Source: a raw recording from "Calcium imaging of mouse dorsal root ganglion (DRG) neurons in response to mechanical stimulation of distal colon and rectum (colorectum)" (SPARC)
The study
The authors keep DRGs connected to the colorectum ex vivo in warm Krebs solution, stimulate the colorectum mechanically and then chemically, and record which neurons respond and in which ganglia they lie.

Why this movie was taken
It is one of many recordings surveying whole ganglia across spinal levels; it was not chosen for what it shows. It films the L6 DRG of a male mouse, 25.8 weeks, saline group. VGLUT2 sensory neurons express GCaMP6f (brighter when calcium rises); widefield. The stimulus, read from the file name, is probably graded colorectal distension (steps from 15 to 60 mmHg); onset times are not recorded. Only a small share of a ganglion's neurons serve the colon. Top: fluorescence as deposited, reduced in size. Bottom: same field, aligned, showing each spot's rise over its baseline relative to its surroundings (black none, white 7%), lightly smoothed. It hides field-wide changes, and focus shifts, movement or debris can light it up; rings or crescents are probably dust. 175 frames over about 35 s (timing from this mouse's other recordings), one in 12 kept, so brief events can be missed. Scale not recorded.

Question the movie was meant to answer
Do any neurons in this ganglion change their calcium signal during the stimulus, and if so which, when and for how long?

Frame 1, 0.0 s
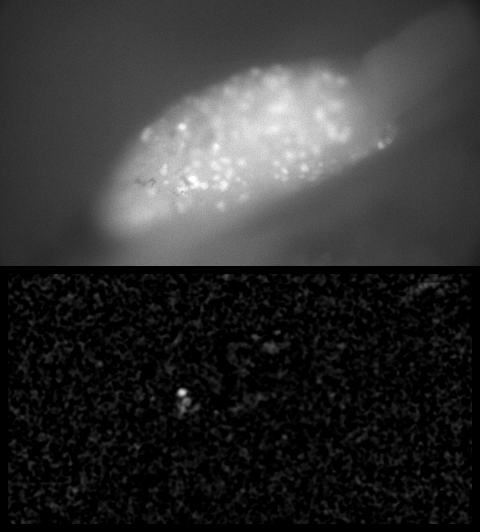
The L6 ganglion holds the cell bodies of sensory neurons, each with one axon branch reaching the periphery and another the spinal cord. Here the ganglion is a swelling packed with round somata, continuous with a paler trunk of nerve or root. L6 afferents generally reach the colorectum through the pelvic nerve. Stretching the gut wall opens mechanically gated channels in their endings, and the resulting spikes travel to the ganglion, where they can invade the soma and open voltage-gated calcium channels. GCaMP6f in VGLUT2 neurons reports that calcium entry. Distension should therefore pick out a few colon-serving neurons from many serving other targets.

Most neurons sit near baseline now: many somata are bright in the raw image but silent in the rise map, so their brightness reflects resting calcium, reporter level and depth rather than activity. One soma, in the half of the ganglion away from the visible trunk, is already well above its own baseline, with weaker signal just beside it. That neuron is probably firing or recovering from recent firing; the weaker patches could be neighbouring cells or scattered light. Since stimulus onset is unknown, ongoing activity and an early distension response are both possible. A faint patch near the far edge is too weak to call.

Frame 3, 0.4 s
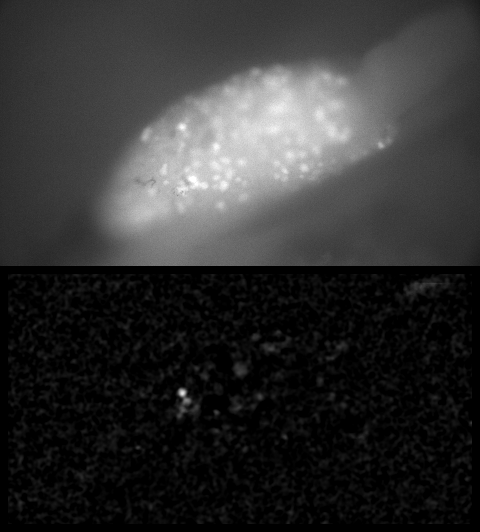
The active neuron keeps its calcium high: its soma stays about as bright in the rise map across these 0.4 s, with no clear decay. GCaMP6f can report a brief spike burst that fades within a second or so in many neurons, although large DRG calcium loads can clear more slowly. Continued firing and slow clearance after earlier spikes both still fit. The weaker signals beside it also persist, and at least one now looks like a separate small spot, which slightly favours neighbouring cells over pure scatter.

Deeper in the middle of the ganglion, a faint, diffuse patch rises by 0.2 s and is still there at 0.4 s. It could be an out-of-focus soma beginning to take up calcium, but a small focus change could also produce it, along with the other faint patches nearby and the dark area next to the active group. Most neurons show no clear response, so nothing yet marks a distension-evoked recruitment.

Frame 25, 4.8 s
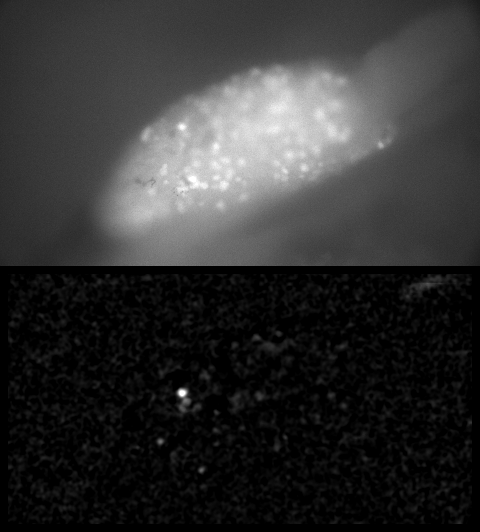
The active neuron is still taking up calcium: its soma climbs further above baseline over the first 2 s, then holds to 4.8 s. Slow clearance of an earlier load would only decline, so renewed or continued firing is the better explanation. Its touching partner climbs modestly over the same time, so scattered light or a small focus change may add to both.

Other neurons act briefly and separately. A compact soma toward the ganglion's far end rises slightly from about 1 s, peaks near 2.6 s and is back to baseline by 4.2 s, as a short spike burst would. Two more appear closer to the edge opposite the first neuron: one emerges around 3.4 s beside dark debris and strengthens, the other becomes clear only at 4.8 s after a faint start near 4 s. All are soma-sized, and the ganglion holds its position throughout, so sideways movement is a poor explanation. Seconds-apart starts in a still ganglion fit ongoing activity in a few afferents at least as well as different distension thresholds.

The diffuse central patch was gone by 1.2 s, so it was not a lasting recruitment and may have been a focus change.

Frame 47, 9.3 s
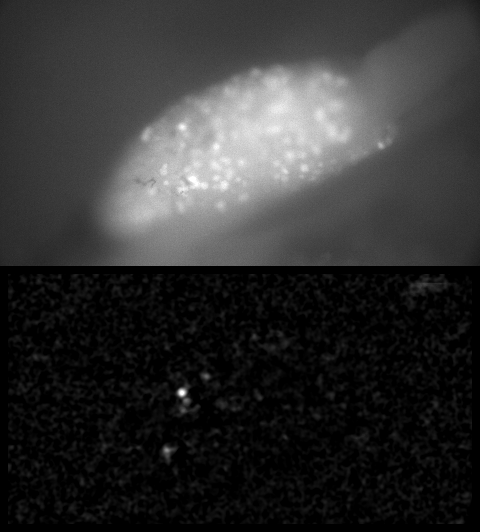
A probable distension response begins in this interval. The ganglion is nudged by a fraction of a soma's width at about 4.9 s and held there to about 9.1 s, and a second distension recording from this mouse shows a small nudge starting at the same moment, so the gut was probably being stretched. A broad, probably deep soma just trunkward of the active cluster starts to brighten within half a second, reaches half its gain in about 1 s and then holds a plateau to 9.3 s. That smooth climb fits summed calcium from repeated spikes better than the abrupt nudge does. In related recordings each distension step lasted 5 s, and some L6 afferents answer even the lowest pressure [PMC6513768].

A small soma on the far-end side of the cluster gives a brief transient around 5.4–6.6 s, and another toward the upper edge rises and persists.

The early active neuron stays high with its partner, as it was before the nudge, so distension did not start its activity. The two candidates from 4.8 s are transient: one is gone by 5.6 s, the other by about 7.0 s. The three-pronged signal at 9.3 s lies near debris and could be movement.

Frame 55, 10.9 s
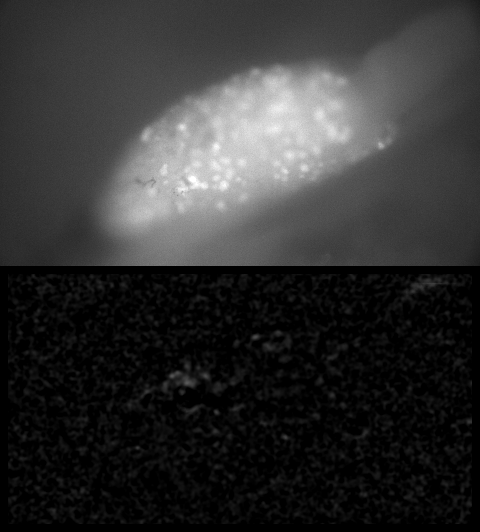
The deep trunkward soma is losing its calcium as the ganglion relaxes. Its signal falls steadily from about 9.5 s and is most of the way to its earlier level by 10.9 s, just after the small nudge ends at about 9.3–9.9 s. GCaMP6f in DRG somata usually returns to baseline within 1–2 s of firing [PMC6513768], so this fits an afferent that stops spiking when a distension step ends.

The early active neuron loses its signal abruptly: its soma stays high through 10.3 s and is almost lost by 10.9 s, although it still stands out in the raw image. So steep a fall, after more than 10 s of elevation, is hard to explain by calcium clearance alone. From 9.5 s its partner disappears and an irregular patchy band with a dark area forms beside it, while the three-pronged signal near the debris comes and goes between 9.3 and 10.7 s. The ganglion as a whole has barely moved sideways, so the surface here has probably tilted or shifted locally as the tissue relaxed. The drop therefore cannot date the end of firing. The smaller soma toward the upper edge merges into the band.

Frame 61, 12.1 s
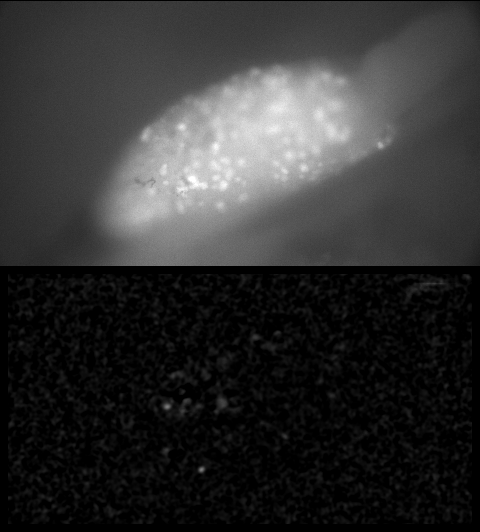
Several neurons take up calcium within about half a second of a new displacement of the ganglion. The tissue moves again at 11.3–11.5 s, slightly farther than before; a second distension recording from this mouse moves at the same time, so this is probably the next pressure step. The deep trunkward soma, which responded during the previous nudge, climbs again from about 11.5 s and is well up by 12.1 s. The small soma on the far-end side of the cluster becomes compact and bright by 12.1 s, and the compact neuron near the opposite edge appears at 11.5 s and is clear by 11.7 s. A repeat in the first two cells at a second step is what stretch-sensitive colorectal afferents should do.

Movement is still a rival where signals have dark partners. The spot near the debris peaks at 11.7–11.9 s beside a dark patch and fades by 12.1 s, so displacement may explain it. The patchy band and dark area beside the first neuron fade, consistent with the local tilt easing. That neuron's strong signal has not clearly returned, and focus prevents saying whether its firing eased.

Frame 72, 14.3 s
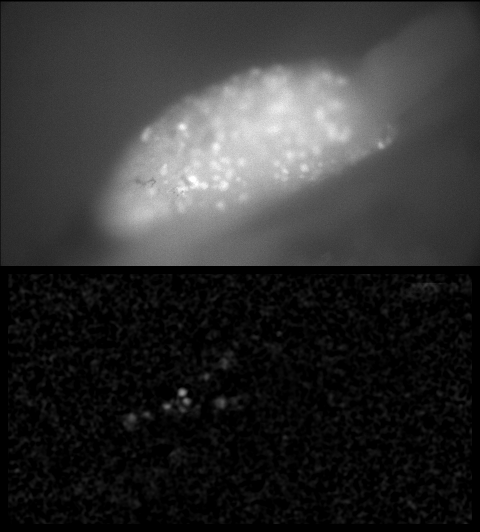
A small group of neurons now holds or repeats calcium signals while the ganglion stays displaced, as expected during a held distension step. The deep trunkward soma reaches a plateau by about 12.5 s and keeps it to 14.3 s, so its afferent probably keeps spiking while the gut is stretched. The small soma on the far-end side of the cluster fires in bursts instead: it peaks near 12.3 s, drops by 13.3 s and returns at 13.9–14.1 s. Toward the far end a compact soma and a broader, probably deeper one rise by 12.9 s and then stay about level. The ganglion's position is nearly constant over these 2 s, so these unequal time courses are better explained by separate firing than by sideways movement, though slow tilt is not excluded.

Where the early cluster lay, two touching round somata re-emerge faintly at 12.5 s and are brighter by 14.3 s. The local tilt has probably eased there, so this could be either uncovered or renewed calcium.

Near the opposite edge the compact neuron fades to a trace by about 13.7 s, the slow fall expected after a brief burst near the start of the step.

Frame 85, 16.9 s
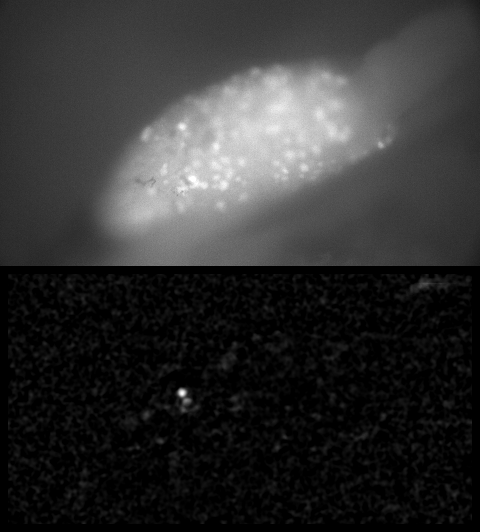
The group response ends as the ganglion moves back toward rest at 16.3 s, 5 s after this displacement began, the step length used in related recordings [PMC6513768]. The deep trunkward soma weakens from about 16.1 s and has lost much of its gain by 16.9 s, as expected when stretch ends, spiking stops and calcium is cleared. The far-end compact and broad somata begin to fade after 16 s. The small soma beside the pair had already quietened by about 15.1 s, so it seems to adapt during the step, and it flickers weakly again near 16.7 s.

The upper soma of the touching pair does the opposite: it steps up by 15.7 s, dips slightly and reaches its highest level of this interval at 16.9 s. Its partner rises with it, more weakly, and the step up coincides with a small shift of the tissue at 15.7 s. Renewed spiking is possible, but a return of this patch of surface to focus would brighten both neighbours in the same way. Dark patches and curved edges around the pair support some movement. A small spot new at 16.9 s needs confirming.

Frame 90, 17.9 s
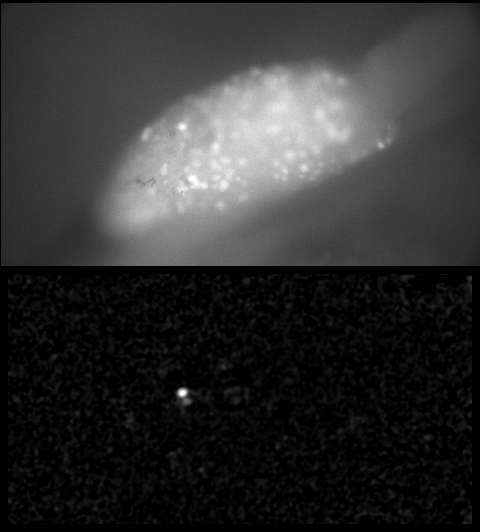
Between displacements the ganglion falls quiet, with only the touching pair still raised. The deep trunkward soma is down to a small remnant by 17.3 s, about a second after the tissue moved back, and the far-end compact soma fades by about 17.5 s. Its broad neighbour becomes faint by 17.9 s. Fading over 1–2 s after the probable stretch ends is what calcium pumps and buffers should produce once spiking stops.

The upper soma of the pair stays strongly raised with no matching fall, so its calcium does not follow the stretch. Its partner holds its weaker signal to 17.7 s and then drops at 17.9 s, just as the ganglion is displaced again, farther than before. The two cells do not diverge until that movement, so their difference is not evidence of separate firing.

The spot new at 16.9 s is lost by about 17.5 s and stays unconfirmed. A faint angular outline trunkward of the pair at 17.9 s is probably displacement, not recruitment.

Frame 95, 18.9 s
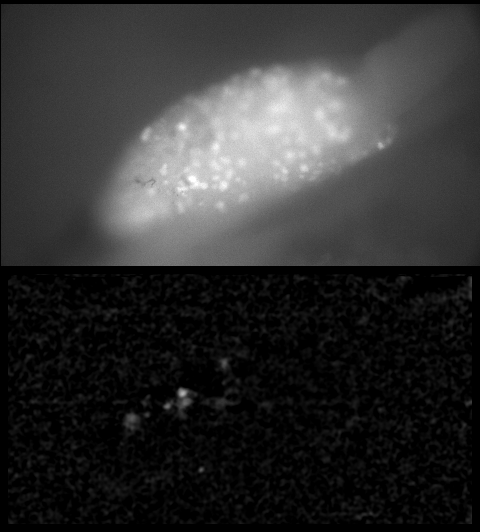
The same small set of neurons begins to respond again as the ganglion is displaced a third time. The tissue jumps at 17.7–17.9 s, farther than before, and is then held; a second distension recording from this mouse jumps at the same moment, so a stronger pressure step is the likely cause. The small soma beside the pair brightens by 18.1 s and is clear by 18.3 s, and the compact neuron near the opposite edge rises over the same 0.5 s. The far-end broad soma grows rounder and brighter through 18.9 s, and the deep trunkward soma starts a slower climb. These cells had lit up and faded with the previous displacement, so their return now strengthens the case for distension-sensitive afferents, although movement at each step could bring the same spots back too. The continued gains after the jump is complete favour calcium entry.

The dominant soma of the pair dims within about 0.2 s, too fast for calcium clearance alone in a soma loaded for seconds, and its partner dips with it. Dark patches and curved edges around them point to displacement. It stays above baseline, so it may still be firing.

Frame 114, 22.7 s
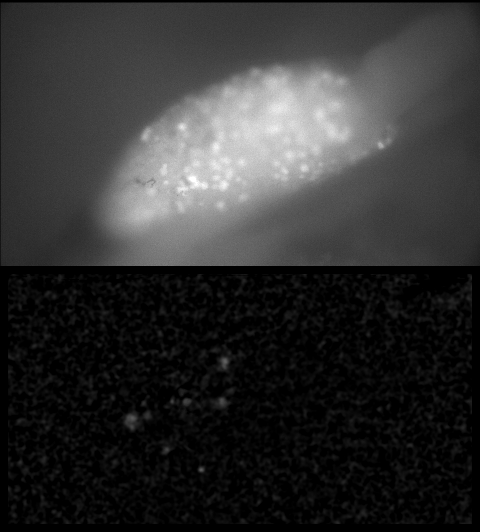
Neurons show strong and varied calcium responses while the ganglion is held in its third displaced position. The compact far-end neuron gives the clearest transient so far: its soma is faint at 18.9 s, peaks near 20.9 s and falls to a trace by 22.7 s, while its broad neighbour stays almost level. The tissue barely moves during the rise, so a spike burst followed by clearance is the best explanation. This cell was also raised, more weakly and for longer, during the previous displacement.

The deep trunkward soma climbs to a plateau by about 20 s and holds it to 22.7 s, a third sustained response of similar size although the ganglion has been pulled much farther this time. That mismatch argues against displacement as its cause. The small soma beside the pair bursts again around 21.1–21.5 s, after a lull near 20.3 s, and the opposite-edge neuron also rises then, before any new shift.

The dominant neuron regains its high signal by 19.5–20.1 s, then dims at 22.1 s and is lost by 22.7 s as the ganglion returns toward rest. Its earlier drop was largely movement, and its firing cannot be timed here. A new spot near the debris is unconfirmed.

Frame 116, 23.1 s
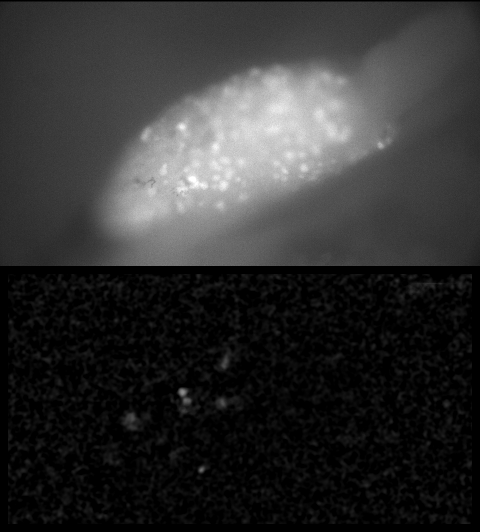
The ganglion has just returned most of the way to rest, 5 s after its third displacement began, so a pressure step has probably ended. The upper neuron of the touching pair reappears at the same time: barely above baseline at 22.7 s, it emerges at 22.9 s and stands out by 23.1 s, with its partner gaining less. A new spike burst could load one soma this quickly, but the tissue moves between 22.5 and 22.9 s, so a return to focus explains the rise equally well.

The deep trunkward soma has hardly begun to fall, as expected if its calcium takes a second or so to clear after stretch ends. The far-end compact neuron's remaining trace fades, completing its decline, and its broad neighbour weakens slightly. The spot near the debris is gone by 22.9 s, too brief to count as a response.

The compact soma near the opposite edge brightens slightly instead of fading, so it is not simply following the stretch. Activity remains confined to a few cells.

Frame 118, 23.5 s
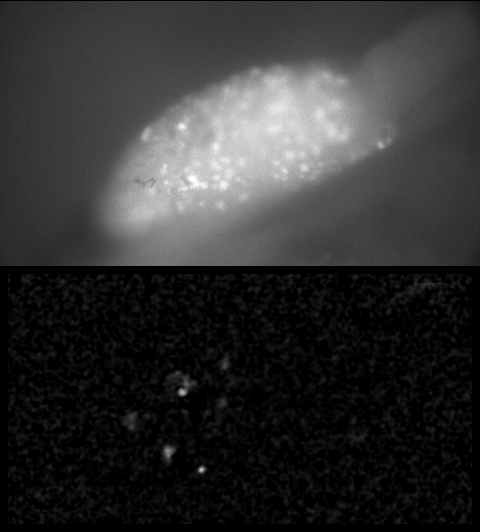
Calcium is clearing from the neurons that responded during the displacement. The deep trunkward soma dims between 23.1 and 23.5 s, about 0.5–1 s after the ganglion moved back, and the broad far-end soma dims with it. This is the fall expected when stretch ends and spiking stops, and the trunkward cell fell similarly after each earlier displacement.

The compact neuron near the opposite edge does the reverse. Its soma brightens steadily and stays round with no obvious dark partner, while the ganglion as a whole holds its position. Fresh calcium entry is the better explanation, and it begins after one probable pressure step has ended and before another has started.

A local disturbance also repeats what followed the first step at 9.3–10.7 s. A three-pronged signal near the debris emerges at 23.3 s and strengthens, while a patchy arc with a dark area forms beside the touching pair. Neither looks like recruited round somata. The partner neuron disappears within about 0.4 s, too fast to rely on calcium clearance, so the surface there has probably tilted; the upper soma stays bright, but its gain may be movement too.

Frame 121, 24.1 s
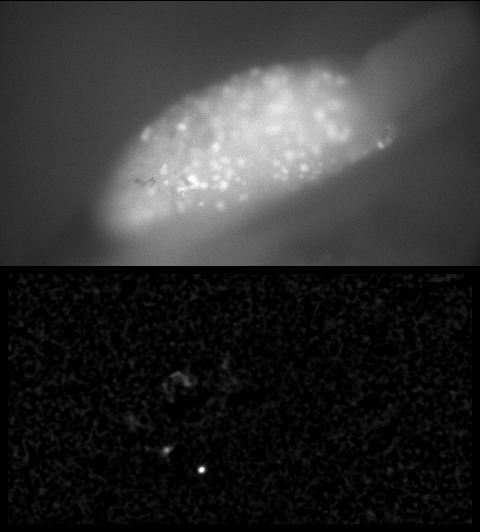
The compact neuron near the opposite edge is taking up calcium fast. Its soma brightens from 23.5 to 24.1 s, becoming the brightest cell in the rise map, and it also stands out more in the raw image. It stays small and round with no dark partner, the ganglion as a whole holds its position, and neighbouring somata show no matching gain. Spiking that adds calcium faster than it clears therefore fits better than movement or a field-wide focus change.

The timing is awkward for a simple stretch response. This cell also lit up soon after the displacements at about 11.3 and 17.7 s, but its steepest rise comes in the pause after the third displacement, when the deep trunkward soma is falling to its resting level. Ongoing or delayed firing is at least as likely as distension driving it directly.

The upper neuron of the pair fades and is lost by 24.1 s as the dark area beside the arc spreads, much as at 10.3–10.9 s, so its firing cannot be judged. The three-pronged signal shrinks to a small spot beside a dark patch, still suggesting movement.

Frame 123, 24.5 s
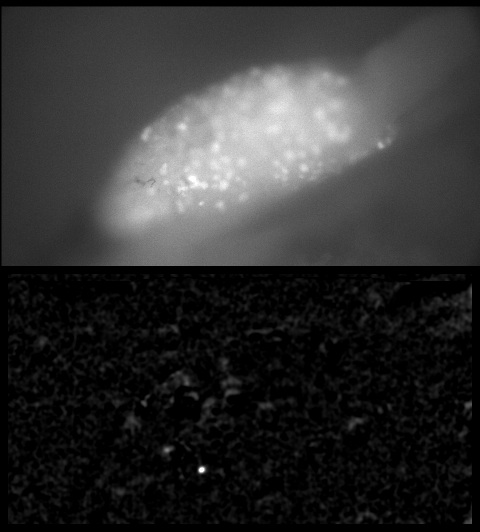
The ganglion is displaced for a fourth time and by the most so far, roughly a soma's width, between 24.1 and 24.3 s. A second distension recording from this mouse jumps at the same moment, so this is probably the highest pressure step pulling on the tissue rather than a chance disturbance. The compact neuron near the opposite edge keeps gaining calcium across the jump: the rise map is already at the top of its scale, but in the raw image its soma still brightens slightly, stays round and gains no dark partner. Its rise began before the jump, so the step did not start it, and sideways misalignment does not explain it; a change of depth could still contribute.

No other neuron is convincingly recruited yet. The deep trunkward soma is at its low point between displacements. Faint crescents with dark partners appear almost together around the lost pair, trunkward of it and along the attached trunk, as expected if the tissue moves or bends unevenly. The spot near the debris weakens slightly and broadens, and the far-end patch stays faint.

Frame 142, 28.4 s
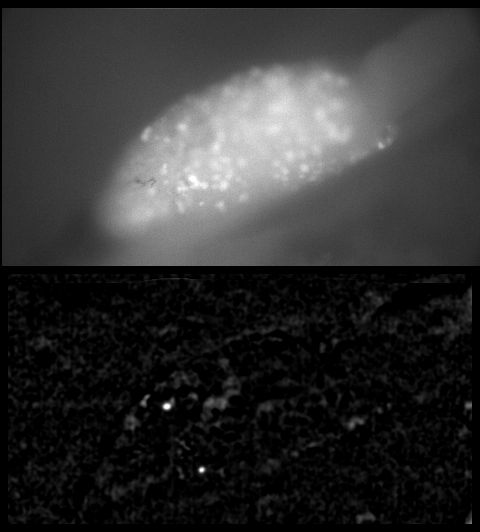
A small soma on the far-end side of the disturbed region gives its strongest calcium rise so far while the ganglion is held in its largest displacement. It is the cell that burst briefly in the three earlier displacements. Its signal starts up about 0.5 s after the jump, is moderate by 25.9 s, pauses to 27.2 s and then climbs to 28.4 s, becoming compact and round. The tissue barely moves during this late climb, so faster spiking explains it better than displacement. A larger response at the largest pull fits an afferent coding distension strength; in the second distension recording the same site also rises during each step.

The deep trunkward soma rises again from about 24.5 s and holds a plateau from 25.5 s, a fourth response. Crescents overlap it now, so its size is uncertain.

The opposite-edge neuron does not simply stay high. It peaks near 25.8 s, then loses about a third of its gain by 28.4 s, which the rise map hides at the top of its scale. Firing probably slowed during the held step, although defocus may add to the loss. The spot near the debris is almost gone by 25.7 s.

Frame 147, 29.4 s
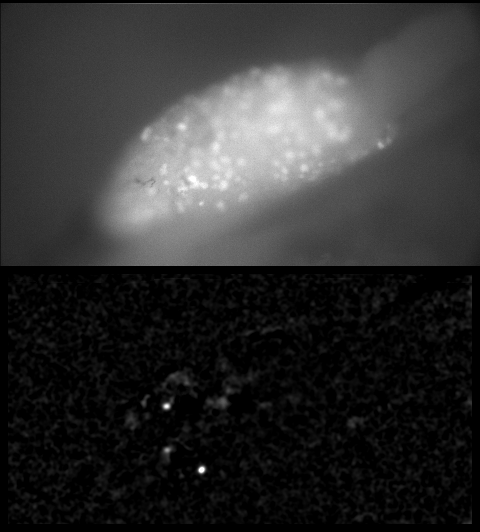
Two active neurons now move in opposite directions. The small soma beside the disturbed region passes its peak near 28.7 s and has begun to dim by 29.2 s, just before the ganglion moves back toward rest at 29.4 s, 5 s after the fourth displacement. Its firing had probably started to slow at the end of the step. The compact neuron near the opposite edge, which had lost calcium until about 28.4 s, gains it again from 28.6 s, while the tissue is still held. Renewed spiking is the best explanation, and opposite trends in two cells favour separate firing histories, though uneven tilt could contribute.

The far-end compact neuron shows a small, brief rise around 29.0 s, far weaker than its transient at 20.9 s, so it does not respond most at the largest displacement.

A spot near the debris emerges at 28.8 s and strengthens through 29.2 s, but gains a blurred tail as the ganglion shifts. Signals there have come and gone with movement before, so it remains unconfirmed. The crescents weaken with the shift, as displacement would predict.

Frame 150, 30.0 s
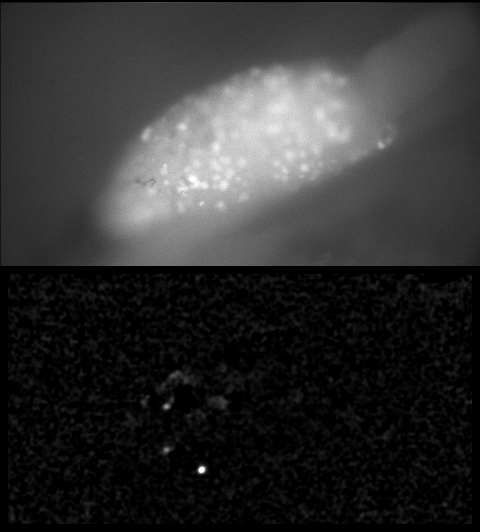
The small soma beside the disturbed region is clearing its calcium now that the ganglion has been released: it dims step by step from 29.4 to 30.0 s. A fall spread over about a second fits pumps and buffers working after stretch-driven spiking stops. The deep trunkward soma begins to weaken over the same time, and the broad far-end soma fades too. Both have faded after earlier displacements, so clearance is a better reading than chance, although the tissue shift at 29.4 s may take away some signal.

The compact neuron near the opposite edge is still gaining calcium. The rise map stays at the top of its scale, but the soma brightens further in the raw image. It therefore keeps spiking, probably faster, after the probable pressure step has ended, which sets it apart from the cells that follow the stretch.

The candidate near the debris loses its blurred tail but keeps a small spot, so movement remains as likely as a brief burst. The arc and dark area beside the disturbed region persist. No new neuron joins.

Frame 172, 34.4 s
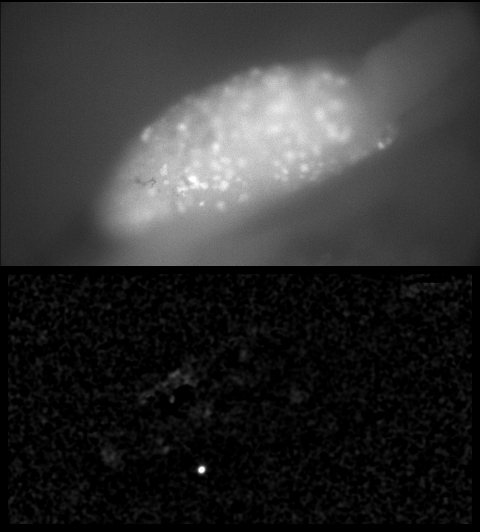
The distension-following neurons return to rest while one compact neuron, near the edge opposite the early cluster, stays active. The small soma beside the disturbed region is faint by 30.8 s and lost by about 31.6 s, and the deep trunkward soma loses most of its gain by 31.5 s. Both decline within about 2 s of the ganglion's release at 29.4 s, and no further displacement follows, as expected if the last pressure step is over.

The opposite-edge neuron climbs to its highest calcium of the recording at about 31–33 s, then starts a slow decline by 34.4 s. The rise map, at the top of its scale, hides both changes. Since it peaks seconds after the probable stretch has ended, a slowly adapting response to held distension does not explain it. Ongoing or after-discharge firing, or slow clearance of a large load, fits better, and a soma brought into sharper focus remains possible because the arc and dark area persist beside the disturbed region.

The candidate near the debris fades by about 32.4 s and then only flickers, so it stays unconfirmed, as do a brief trunkward spot at 33.6 s and a diffuse far-end patch at 34.4 s.

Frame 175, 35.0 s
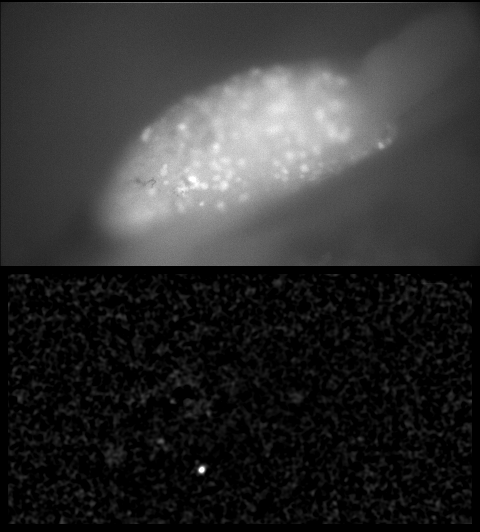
The compact neuron near the edge opposite the early cluster still holds high calcium when the recording stops, but it has begun to recover. Its soma stays round and at the top of the rise map's scale, while in the raw image it has slipped a little below its 31–33 s peak. The film ends before the recovery is complete. Slower firing with gradual clearance fits, and the ganglion has not shifted sideways since 29.8 s, so sideways movement does not explain the decline.

No other neuron is convincingly recruited. Near the debris one small spot strengthens at 34.8 s, and the diffuse far-end patch weakens; the last frame is noisier, so neither can be confirmed.

Overall, the neurons fall into two kinds. The deep trunkward soma and the small soma beside the early cluster rise during the ganglion's displacements and fall after them, so they probably answer colorectal distension. The opposite-edge neuron changes most but keeps its own timing, and the far-end compact cell responds mainly in the second and third displacements. Stimulus times are inferred from the tissue's movement, so these assignments are probable rather than proven.

